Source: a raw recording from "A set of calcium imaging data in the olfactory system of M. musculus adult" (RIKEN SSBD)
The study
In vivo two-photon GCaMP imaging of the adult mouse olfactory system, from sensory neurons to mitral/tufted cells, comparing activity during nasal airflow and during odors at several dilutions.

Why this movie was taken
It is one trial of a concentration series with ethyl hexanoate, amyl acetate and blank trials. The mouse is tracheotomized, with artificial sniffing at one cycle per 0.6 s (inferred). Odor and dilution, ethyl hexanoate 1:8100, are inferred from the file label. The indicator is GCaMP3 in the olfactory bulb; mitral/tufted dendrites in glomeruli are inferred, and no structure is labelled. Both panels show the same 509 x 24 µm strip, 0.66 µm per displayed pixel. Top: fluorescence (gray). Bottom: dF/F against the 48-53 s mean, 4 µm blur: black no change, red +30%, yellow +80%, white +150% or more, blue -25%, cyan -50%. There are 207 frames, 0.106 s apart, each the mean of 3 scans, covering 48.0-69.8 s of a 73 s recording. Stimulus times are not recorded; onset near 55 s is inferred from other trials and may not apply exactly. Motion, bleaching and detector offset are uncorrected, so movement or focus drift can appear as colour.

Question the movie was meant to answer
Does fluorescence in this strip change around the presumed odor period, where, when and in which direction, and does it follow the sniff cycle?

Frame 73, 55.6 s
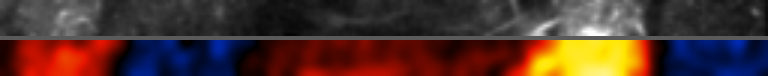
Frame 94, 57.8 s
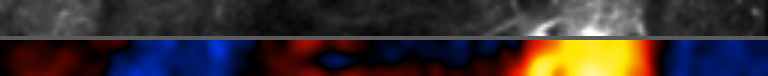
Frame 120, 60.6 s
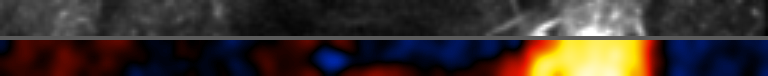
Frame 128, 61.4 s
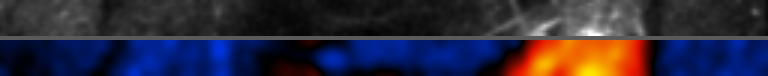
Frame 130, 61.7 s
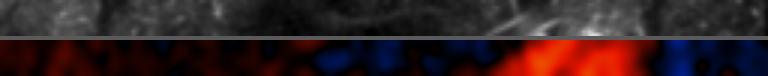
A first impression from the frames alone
A narrow oblique compartment beside the responder keeps its raised signal to the end of the recording, about 8 s after odor drive ends, and its slower decay may already show in the first trough of the response. Seen in frames: at the first trough (55.4 s) this flank is higher than the body of the glomerulus. It is again the highest zone during offset (61.7-62.0 s). From 62.3 s to 69.8 s it is a sharply bounded raised band beside a depressed glomerulus, with little net decay, though it narrows and weakens in shared sniff troughs such as 63.2 s. Established: GCaMP3 alone decays in well under a few seconds, so it cannot hold a signal this long. Inference: the early difference suggests a slow compartment recruited from the first sniff, rather than something that appears only at offset. Candidates are a dendrite with a plateau or persistent firing, a juxtaglomerular neuron with a long afterdischarge, or a labelled process with poor calcium extrusion. The band seems to lie over a dim wedge between labelled processes, so a small absolute gain would look large as dF/F. A lasting border movement therefore remains a real rival.

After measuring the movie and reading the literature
Strip beside odor-driven cluster stays bright afterward
In one mouse's smell center, a thin strip beside a strongly odor-driven cluster stayed bright for about eight seconds after the response ended in both trials of one odor, while the cluster itself fell below its starting level; whether this is nerve activity or a small focus change is untested.

What cannot be settled comes first. No static channel, depth series or repeated trial exists, so neither the cause nor the cell type of this signal is tested.

The first reader's observation holds. A slanted strip beside the main responding glomerulus stays raised after the odor response, while the glomerulus falls below its starting level. With a region chosen only from a different movie, the strip stays at +53% from 63.2 s to the end, against baseline windows within 3.5%, and shows no decay. In the first trough it is at +83% and the glomerulus at +40%; the other ethyl hexanoate trial shows a smaller gap. The strip is already raised by then, which is not proof of slower decay.

Persistence appears in 2 of 2 ethyl hexanoate trials, in 0 of 2 amyl acetate trials and in 0 of 1 blank. The same region also rises during amyl acetate in 2 of 2 trials, when the main glomerulus is below baseline, so light spilling from that glomerulus is not sufficient. The blank rises by 15% too, so it is not a clean blank. The resting image plus the amyl acetate pattern accounts for 93% of the variance after ethyl hexanoate, against 74% without it. Part of that match is the dimming of an adjacent process, and the map match in the second amyl acetate trial is no better than its own baseline extremes; only its amplitude is clear.

Sideways movement is unlikely: landmarks stay within about 0.3 um, no shift improves the fit, and a planted shift was found. A local change of focus remains a serious rival. The gain is smooth, a spot inside the strip keeps its contrast instead of brightening, and fine texture falls in the strip and the crossing dendrites in both ethyl hexanoate trials. That corrects my earlier reading of the spot. Against focus change are the rise within the first sniff, the recovery before the next ethyl hexanoate trial, and little texture change elsewhere. I put calcium in tissue distinct from the glomerulus at about 60%.

If it is calcium, lingering odor, release from inhibition and lasting firing are not separated. The strip's sniff ripple doubles here but barely grows in the other trial. One amyl acetate trial separates the strip from glomerular depression clearly, the other less so.

Averaging and blur soften the strip but cannot create it in two movies and not three. The nearest opened paper, PMC13066794, reports odor-specific, inverted post-odor states in whole mitral/tufted glomeruli. What would be new is the small strip that stays on after only one odor, in one mouse. The likely source paper could not be read.

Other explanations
1. Local focus change, swelling or vascular effect, about 30%. FOR: smooth gain, reduced fine texture in band and crossing dendrites in 2 of 2 EH trials, glomerulus and thin processes dimmer at the same time; trial 4 (AA2700) lacks the landmark spot seen in the other 4 movies, so the field does drift between trials. AGAINST: rise within the first sniff (residual +10 to +13 at 55.0-55.3 s after spill-over removal), return to similar baseline ratio in the next EH trial, stable spot position, little texture change in other regions.
2. In-plane border movement, about 3%: best shift is zero. Fluorescence balance disfavours it here (+16,439 against -5,227) but not in EH2700 (+8,938 against -9,572).
3. Glomerular spill-over alone, about 5%: it adds to the signal during odor, but cannot explain AA or the post-EH state with the glomerulus below baseline.
CAUSES of persistence, if calcium, not separated: lingering odor (the blank has an odor-like response, so residue is possible; yet the weaker dilution left more in the 1 pair available), release from inhibition (the glomerulus is depressed in the same periods; only AA8100 clearly separates them), lasting intrinsic firing, or slow extrusion (less likely, since the band falls within about 2-3 s in AA).
4. Ratio display alone: excluded, because the absolute gain is 15 units, over 10 baseline SD.

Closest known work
Nearest opened: PMC13066794, mitral/tufted glomeruli, awake mice, GCaMP6f. Same: seconds-long, odor-specific post-odor state that inverts the odor response, as the main glomerulus does here. Differs: whole glomeruli, many trials, awake. Left as new, if real: a strip beside one glomerulus that is on during odor and stays on after only one of two odors. Only passages were read.
PMC6597857 (opened): sister tufted cells of one glomerulus differ in timing and some mitral responses outlast sensory input; single inhalations, not many seconds.
PMC3578271 (opened): juxtaglomerular ON, OFF and inhibited cells, with responding cells within 20 um of the glomerulus; OFF rises are transient and the cells differ.
PMC4219419 (opened): slow, diverse mitral and interneuron dynamics to 15-s odor.
PMC3610170 (opened): glomerular time courses; no such strip in passages read.
Patterson et al. 2013 PNAS 'odor afterimage' and Carlson et al. 2000 long-lasting mitral depolarizations: not opened, known from bibliographies.

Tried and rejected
Withdrawn: my earlier statement that a spot within the band brightens in place. Its local contrast is unchanged in both EH trials; it supports position only. In-plane shift: rejected with planted-shift control. Spill-over: two slopes (0.145, 0.241) leave +17 to +18 here; in EH2700 +9 to +12. Mirror of glomerular depression: not sufficient in AA8100, weaker in AA2700. Ripple as proof of firing: not repeated clearly in EH2700. Saturation: under 0.07% of pixels. Dose: one pair only, not testable.
Processing: 3-scan averaging and smoothing can soften edges and make the gain look smooth, but cannot create an 8-s change absent from 3 of 5 movies. The ratio display exaggerates it. Starting the excerpt at 48 s and ending it at 69.8 s hides earlier drift and the final decay. One optical plane cannot separate depth.

